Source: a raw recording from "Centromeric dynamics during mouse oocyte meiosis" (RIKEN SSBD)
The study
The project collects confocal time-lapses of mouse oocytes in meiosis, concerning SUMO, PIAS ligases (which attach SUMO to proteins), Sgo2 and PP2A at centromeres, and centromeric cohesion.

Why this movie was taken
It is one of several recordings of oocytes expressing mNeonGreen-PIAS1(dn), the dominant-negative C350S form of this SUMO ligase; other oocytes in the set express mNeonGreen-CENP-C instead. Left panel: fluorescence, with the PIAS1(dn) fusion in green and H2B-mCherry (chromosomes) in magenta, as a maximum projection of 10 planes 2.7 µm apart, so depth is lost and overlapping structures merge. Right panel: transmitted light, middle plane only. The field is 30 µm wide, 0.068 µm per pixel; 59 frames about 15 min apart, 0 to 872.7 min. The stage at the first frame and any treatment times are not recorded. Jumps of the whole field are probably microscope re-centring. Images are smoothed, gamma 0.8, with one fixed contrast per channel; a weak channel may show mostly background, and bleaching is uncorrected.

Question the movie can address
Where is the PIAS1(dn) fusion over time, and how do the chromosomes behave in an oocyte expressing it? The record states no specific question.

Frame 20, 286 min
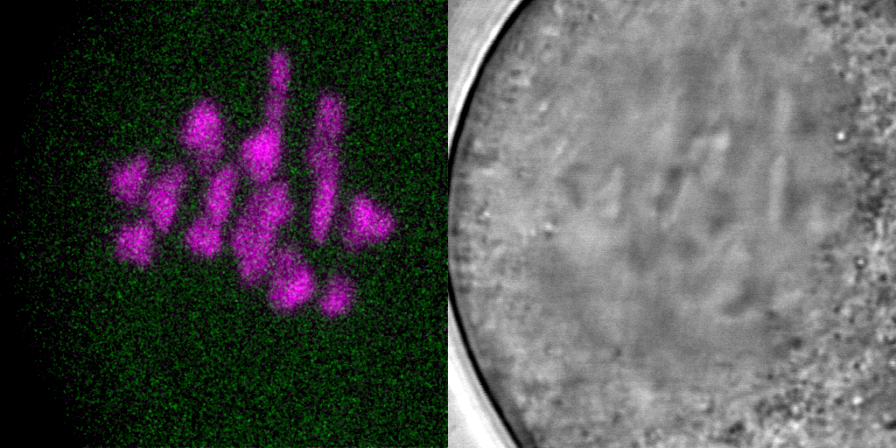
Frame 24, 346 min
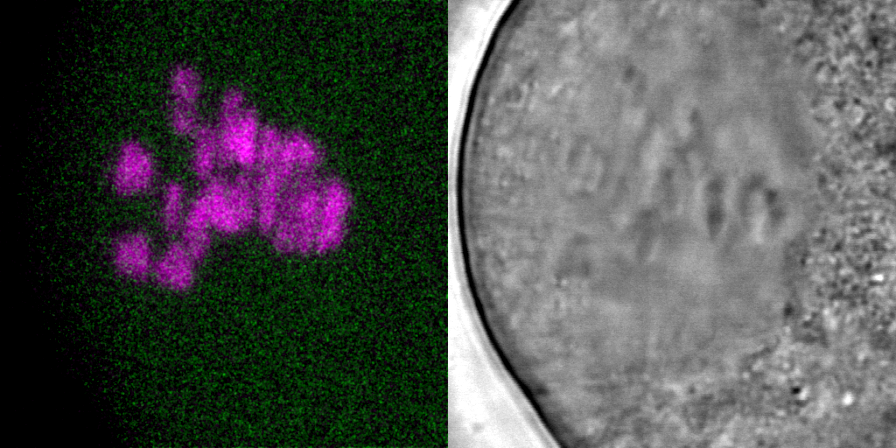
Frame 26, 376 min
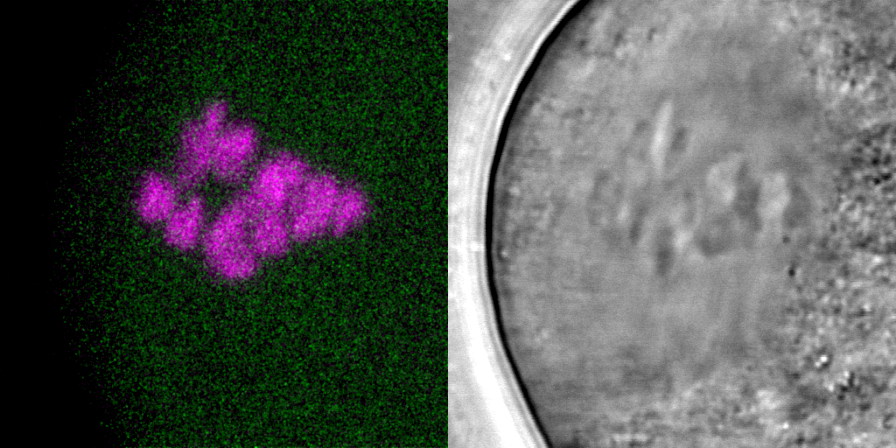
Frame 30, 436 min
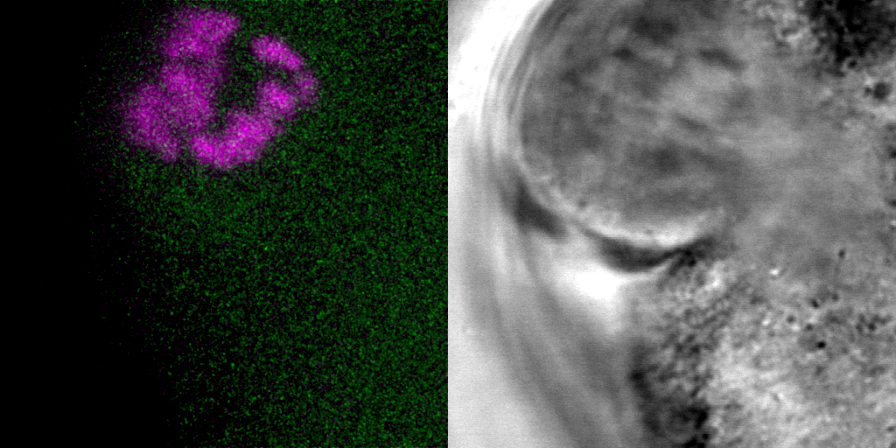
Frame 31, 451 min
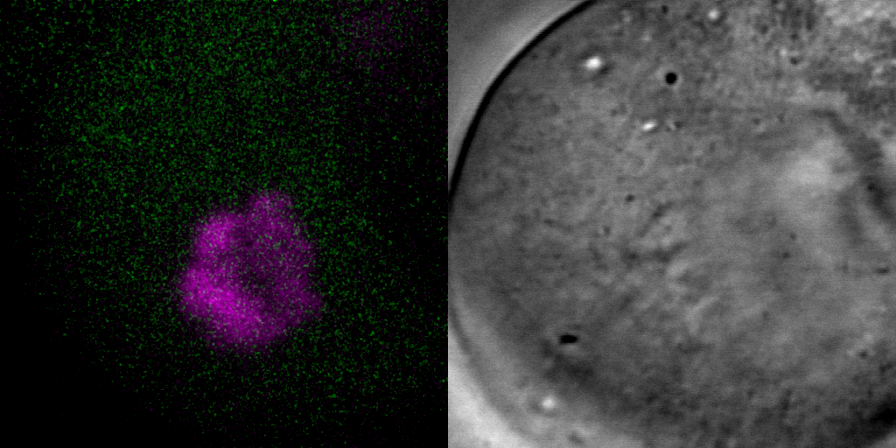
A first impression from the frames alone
Probable anaphase I onset without a stable metaphase plate in the 15-min samples. Seen: the best plate-like band (361 min) has loosened by 376-391 min, leaving a gap and a body about 7 µm long standing off one side. At 421 min well over 20 smaller bodies seem distinguishable, and at 436 min a deep cortical protrusion has formed. Established: the spindle checkpoint delays anaphase, but mouse oocytes tolerate a few misaligned bivalents. Inference: anaphase may have started while several bivalents were off the equator. That would suit a weakened checkpoint or early cohesin release, perhaps linked to altered SUMOylation. A plate lasting under 15 min, or a tilted plate, could look the same. One oocyte cannot assign this to PIAS1(dn).

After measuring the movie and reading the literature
Loosened chromosome plate may be a tilting spindle
In this mouse egg cell the chromosomes seem to drift out of line just before they separate, but two egg cells without the test protein show similar loosening with no separation at all, so this flattened view cannot show that the cell divided with its chromosomes out of place.

What cannot be tested comes first: the z-planes are lost, so a tilted plate and a disordered one cannot be separated directly, and 0 of 2 opened CENP-C controls reach anaphase. The maximum projection and 15-min sampling could therefore have produced the finding.

Before anaphase I, the 20 bivalents of a mouse oocyte form a plate: a band from the side, a disc along the spindle. In this one oocyte the array narrows to 8.3 µm at 361 min, stays below 9.5 µm for two more samples, and is 11.8 µm wide at 406 min. Many small bodies at 421 min (34 watershed pieces) and a cortical protrusion at 436 min place anaphase I around 406-421 min. So the observation is largely there, except that the plate-like phase lasts about 30 min and the 7 µm body may be an overlap.

Does this show anaphase without a stable plate? Three of five other movies say that apparent loosening alone is no such sign. CENP-C L20 passes from 11.6 µm to a 5.6 µm band with clear fibres and back to 10.4 µm within 90 min, without anaphase. CENP-C L15 varies between 8.0 and 11.8 µm. PIAS1(dn) L8 loosens to 12.8 µm, recompacts to 5.9 µm and divides. I infer that tilt is the likeliest cause, at about 60%.

Several measurements do not support that reading. Fibre anisotropy and bivalent elongation failed to track width consistently. A simulated tilting plate widens at constant length, whereas the real array shortens from 14.4 to 12.1 µm, and its outline at frame 28 is rounder than any simulated tilt. Simulated off-equator bivalents fit no better, since they lengthen the array. The correlation of width and length is clear in only one movie, L15. A few off-equator bivalents therefore remain quite possible (about 35%), alone or with tilt.

That would be ordinary: the nearest paper opened, PMC3898714, states that mouse meiosis I is unaffected by rare misaligned bivalents. Nothing established here is new beyond it.

A role for PIAS1(dn) is untested. Two of four PIAS1(dn) oocytes are broad in the last sample before anaphase (main, L30) and two are narrower (L8, L31). All four divide about 6-8 h after envelope breakdown while 0 of 2 CENP-C oocytes do by 13-14 h, but CENP-C expression itself may delay division. The probable source, Ding et al. 2018, could not be read; a later paper summarises its PIAS role as after anaphase I. The z-stacks and a neutral control would settle it.

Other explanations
1. A few truly off-equator bivalents at anaphase, alone or with tilt, within the normal tolerance of mouse oocytes: about 35%. For: separate bodies at frames 26-28; width/length of frame 28 above that of simulated tilted plates; PMC3898714 says rare misaligned bivalents do not affect the division. Against: simulated off-equator bivalents lengthen the array as well as widen it, which frames 25-28 do not show.
2. Checkpoint weakening or early cohesin release caused by PIAS1(dn): about 4%. For: 4 of 4 PIAS1(dn) oocytes reach anaphase (brackets about 6.5-7.0, 7.8-8.3, 6.3-7.0, 6.7-7.4 h after envelope breakdown) and 0 of 2 CENP-C oocytes by about 13-14 h. Against: CENP-C expression may delay anaphase; no neutral control; 1 of 4 (L8) makes a tight plate just before anaphase. Cause entirely untested.
3. Noise, bleaching or field drift: about 1%; the shape change is several µm and seen in transmitted light too.

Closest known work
Nearest: PMC3898714 (passages opened). Same: mouse oocyte meiosis I, weak checkpoint response to a few misaligned chromosomes; it cites Lane 2012, Gui and Homer 2012, Sebestova 2012. Differs: Rec8-TEV and Mlh1 oocytes, no PIAS. Nothing is left as established new beyond it.
PMC3220673 (passages opened): checkpoint strength; a single bivalent delays anaphase in half oocytes. Differs: no SUMO manipulation.
PMC12436617 (passages opened): summarises Ding et al. 2018; concerns cohesin protection, not plate shape.
PMC11496499 (passages opened): Aurora-B SUMO-site mutants misalign chromosomes in mouse oocytes; different protein, and polar body extrusion is inhibited, not advanced.
PMC12457643 (passages opened): measures alignment by 3D principal components of chromosome position, which this projection cannot give.
PMC5222697, PMC6679583 (abstracts only): SUMO/PIAS in worm oocytes. PMC1762334 (abstract only): PIASgamma loss in human cells prolongs metaphase.

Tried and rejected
Fibre anisotropy against array width: no correlation in 4 of 4 movies. H2B elongation coherence as a tilt measure: inconsistent (rho -0.30, 0.60, 0.34, -0.06, 0.33, 0.40 in six movies), hence rejected. Width-length correlation: main frames 20-28 rho 0.57 (p=0.11), frames 25-28 -0.80 (p=0.20), L8 0.06, L15 -0.54 (p<0.001), L20 -0.09, L30 -0.13, L31 0.00; no general tilt signature. An analytic disc model gave widths of 9-14 µm at 15-30 degrees, but the rod simulation gave only 6-8 µm at 10-30 degrees with its smaller plate, so I do not estimate the tilt angle. I withdrew my first claim that the rounding outline itself shows tilt: tilt alone keeps the length constant. Watershed counts oversegment. Anaphase timing is confounded by CENP-C expression. The two other CENP-C movies (L1, L6) were not opened (limit of five).

